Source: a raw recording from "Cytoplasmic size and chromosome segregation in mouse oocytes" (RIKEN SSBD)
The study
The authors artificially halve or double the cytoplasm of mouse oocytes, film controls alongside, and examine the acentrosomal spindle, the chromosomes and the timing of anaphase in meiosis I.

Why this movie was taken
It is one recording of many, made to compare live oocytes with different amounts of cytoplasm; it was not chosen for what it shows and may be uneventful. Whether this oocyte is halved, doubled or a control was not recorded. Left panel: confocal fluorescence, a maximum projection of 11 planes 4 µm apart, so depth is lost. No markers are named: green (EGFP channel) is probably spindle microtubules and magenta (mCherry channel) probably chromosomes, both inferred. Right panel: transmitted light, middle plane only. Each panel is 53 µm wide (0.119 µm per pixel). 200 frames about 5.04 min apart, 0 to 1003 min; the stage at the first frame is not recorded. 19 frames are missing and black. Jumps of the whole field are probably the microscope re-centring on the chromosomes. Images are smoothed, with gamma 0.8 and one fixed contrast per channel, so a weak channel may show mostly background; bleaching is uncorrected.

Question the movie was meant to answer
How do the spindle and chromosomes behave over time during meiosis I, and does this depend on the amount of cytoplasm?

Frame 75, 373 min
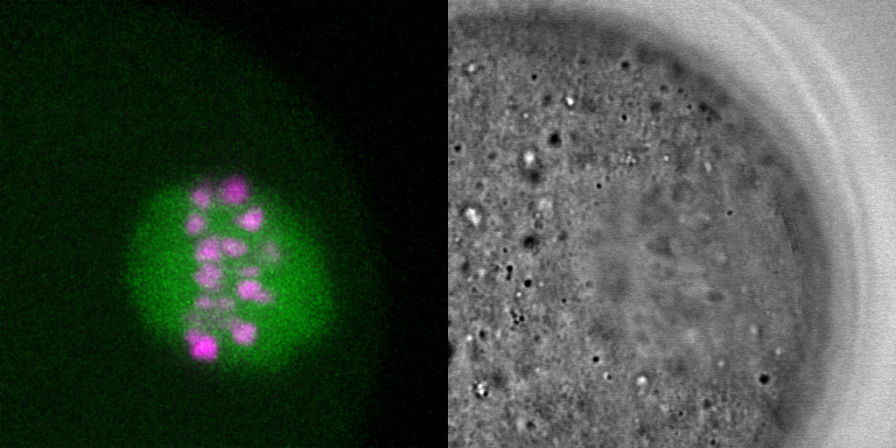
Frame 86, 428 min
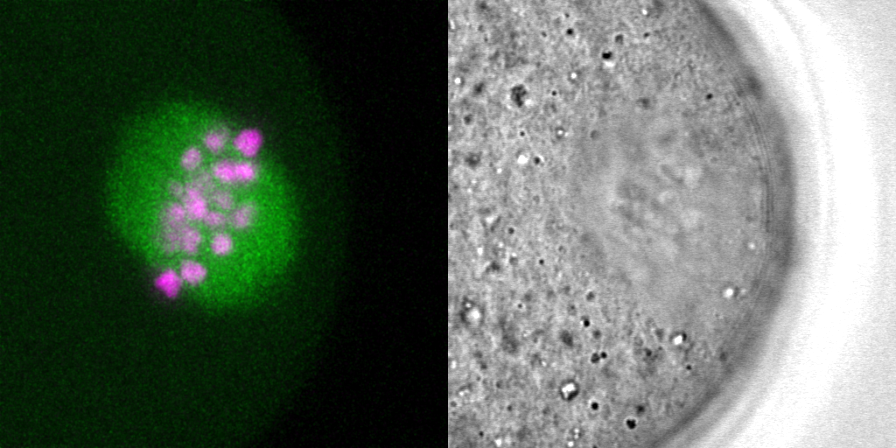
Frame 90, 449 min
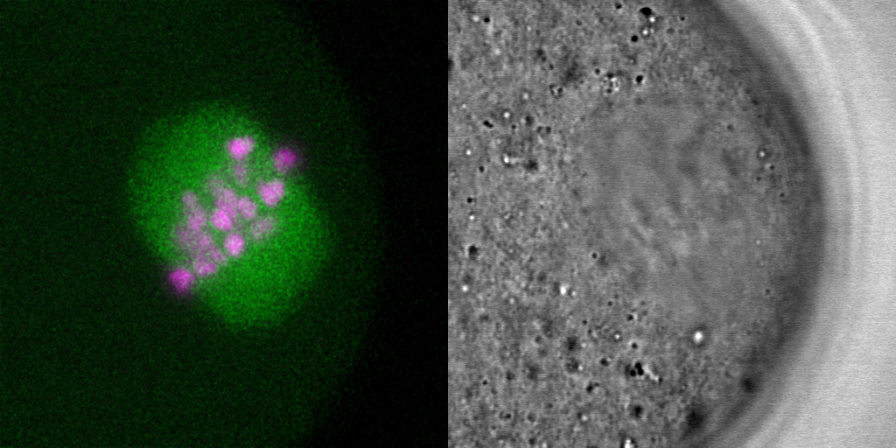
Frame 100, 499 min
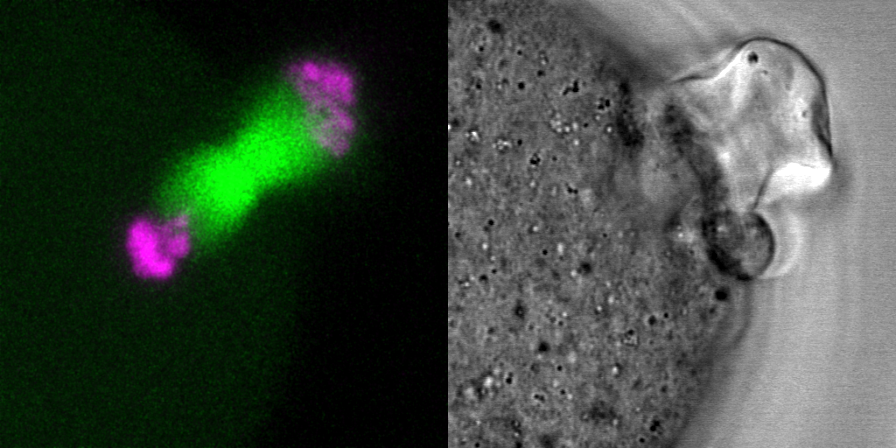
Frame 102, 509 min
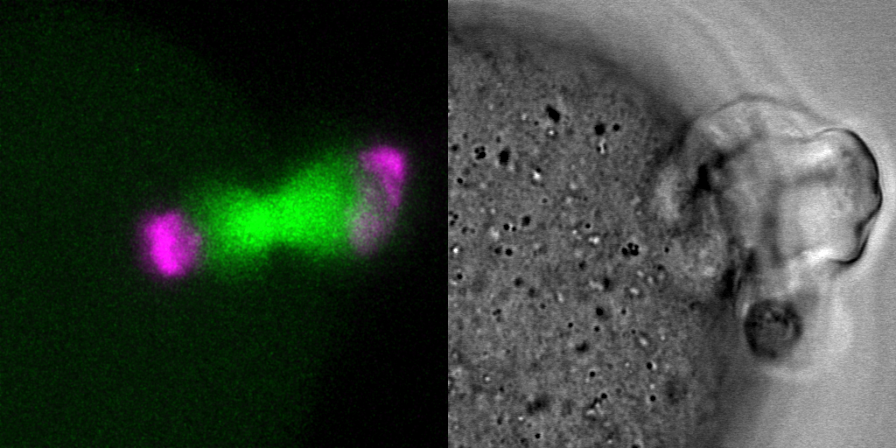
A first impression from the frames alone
The spindle gives up a cortex-facing orientation and swings about 90° to lie parallel before anaphase I. Seen: at 373 min the bivalent belt lies parallel to the nearest cortex, so one spindle end faces it, the usual layout for polar body extrusion. The belt is oblique by 428-454 min, and at 484 min the two chromosome sets are separating alongside the cortex. Inference: the chromosomes stay on the same side of the cell throughout, so in-plane rolling of the whole oocyte should not change the angle between spindle and local cortex this much. A real loss of anchoring, or torque from cytoplasmic flow or cortical actomyosin, is therefore more likely. The oocyte would then depend on a later anaphase rotation to divide asymmetrically. Caveat: depth is lost, so the truly nearest cortex could lie above or below the spindle.

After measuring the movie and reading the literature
Egg-cell spindle turns sideways before dividing
In a flattened view of one mouse egg cell, the chromosome-separating spindle first points at the nearest cell edge, comes to lie alongside it over about two hours, separates the chromosomes there, and then swings outward so that one set leaves in the polar body.

What could not be shown comes first. The three-dimensional spindle-cortex angle cannot be measured from a projection; the granule rotation test failed because granules decorrelate between frames; and a clear cortex-facing to parallel turn near the cortex was found in 1 of 4 movies, this one.

A mouse oocyte usually brings its first meiotic spindle to the cell edge with one pole leading. In frames 61-71 this one looks so: plate normal 2±6° and microtubule axis -4±8° from the local cortical normal. The projected microtubule axis then turns to -46±8° (frames 75-85), -59±3° (86-90) and -76±2° (91-95); the plate reaches -13°, -29° and -51°. At frame 96 the chromosome sets separate at 83°. The observation is confirmed as a projected turn, but it began before frame 75.

Projection matters. With tilts allowed by the plate's width and the section's radius, the true change is probably 20-70°, with medians of 43-48° from the spindle and anaphase axes and only 22° from the plate. Rolling alone (10° or less) fits 2%, 0.4% and 27% of draws respectively. A real turn is likely, a 90° one is not shown. The microtubule axis runs ahead of the plate by a median 27-30°, but differences up to 31° occur in two other movies, so this is not strong evidence for a non-rigid turn.

The sequel is a recognised route. At frame 97 two protrusions flank a furrow; within about 25 minutes the axis swings outward and one set occupies the larger protrusion. All three other movies also enter anaphase parallel or oblique in projection, two with clear twin protrusions. PMC6168559 describes non-perpendicular meiosis I spindles in untreated oocytes that still divide asymmetrically once one pole anchors, and PMC3179692 the same geometry in meiosis II. What is left as new is the earlier loss of a perpendicular position, in one oocyte.

The cause is untested. Loss of anchoring, flow and actomyosin torque were not imaged; a weakly anchored, round spindle settling along the cortex as it lengthens fits as well. The first reader's interpretation is thus partly supported: reorientation is likely and later rotation accompanied the asymmetric division here, but mechanism and dependence are inference. The source abstract does not mention orientation; the full paper was not accessible. I score it as a new case of a known behaviour, to be settled only with the original stacks.

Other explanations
1. Whole-oocyte rolling seen in projection (about 20%). A rigid roll keeps the 3D angle, but a tilted radial vector could mimic part of the change. Excluded in 98-99.6% of draws using the spindle or anaphase axis, but only 73% using the plate. The decisive granule test failed.
2. Weak axis of a round spindle (about 5% as the whole story). The plate also turns by 50-60° in projection and the separating sets fix the end point; but it may inflate the early microtubule turn.
3. Torque from cytoplasmic flow or cortical actomyosin, the first reader's idea (about 25-30%): possible, untested.
4. Passive remodelling and settling of an elongating spindle (about 50%): also untested.
5. Altered cytoplasmic volume: this oocyte fits radius about 37 µm, L29 and L21 about 30 (volume ratio about 0.53, inference on size class). Parallel or oblique anaphase occurs in both, so 4 movies give no sign that size decides it; this is far too few to test.
6. Phototoxicity or culture: untestable.

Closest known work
PMC6168559 (opened), nearest. Live mouse meiosis I: most spindles start anaphase perpendicular; cortical non-perpendicular ones (10° or more) in untreated oocytes divide asymmetrically if one pole anchors, migrates and protrudes (n=13, Fig. 8f and Movie 33 by caption). It cites Elbaz 2010 (not opened) for a parallel spindle that rotates 90° after anaphase. Same: parallel or oblique onset, protrusion, asymmetric outcome. Different: orientation was scored in the frame just before anaphase, and its mean midzone-cortex distance is 7.1 µm against about 15 µm here (spindle centroid). Left as new: only the earlier loss of a perpendicular orientation, 1 oocyte.
PMC3179692 (opened): meiosis II; parallel spindle, local furrow, cap protrusion, rotation.
PMC8448345 (opened): RhoA/Cdc42 forces in meiosis II rotation.
PMC6063951 (opened): bivalent reorientation, not whole-spindle turning.
PMC9993042, PMC3256179, PMC7125192: search results only, not opened.

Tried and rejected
Granule tracking as rotation reference: positive control worked, real data decorrelated, no conclusion. My first claim that edge-on plates make the projected angle nearly the true one: withdrawn after a check, which gives smaller and uncertain 3D changes. My first claim that the axis leading the plate is distinctive: weakened, as similar differences occur in L29 and L21. Foreshortening as the sole cause of the round spindle: not supported, as projected area does not fall, but partial tilt stays possible. Plate covariance angle from frame 96 on, circle fits after frame 97, and L29 normals with the spindle near the centre: rejected as invalid.

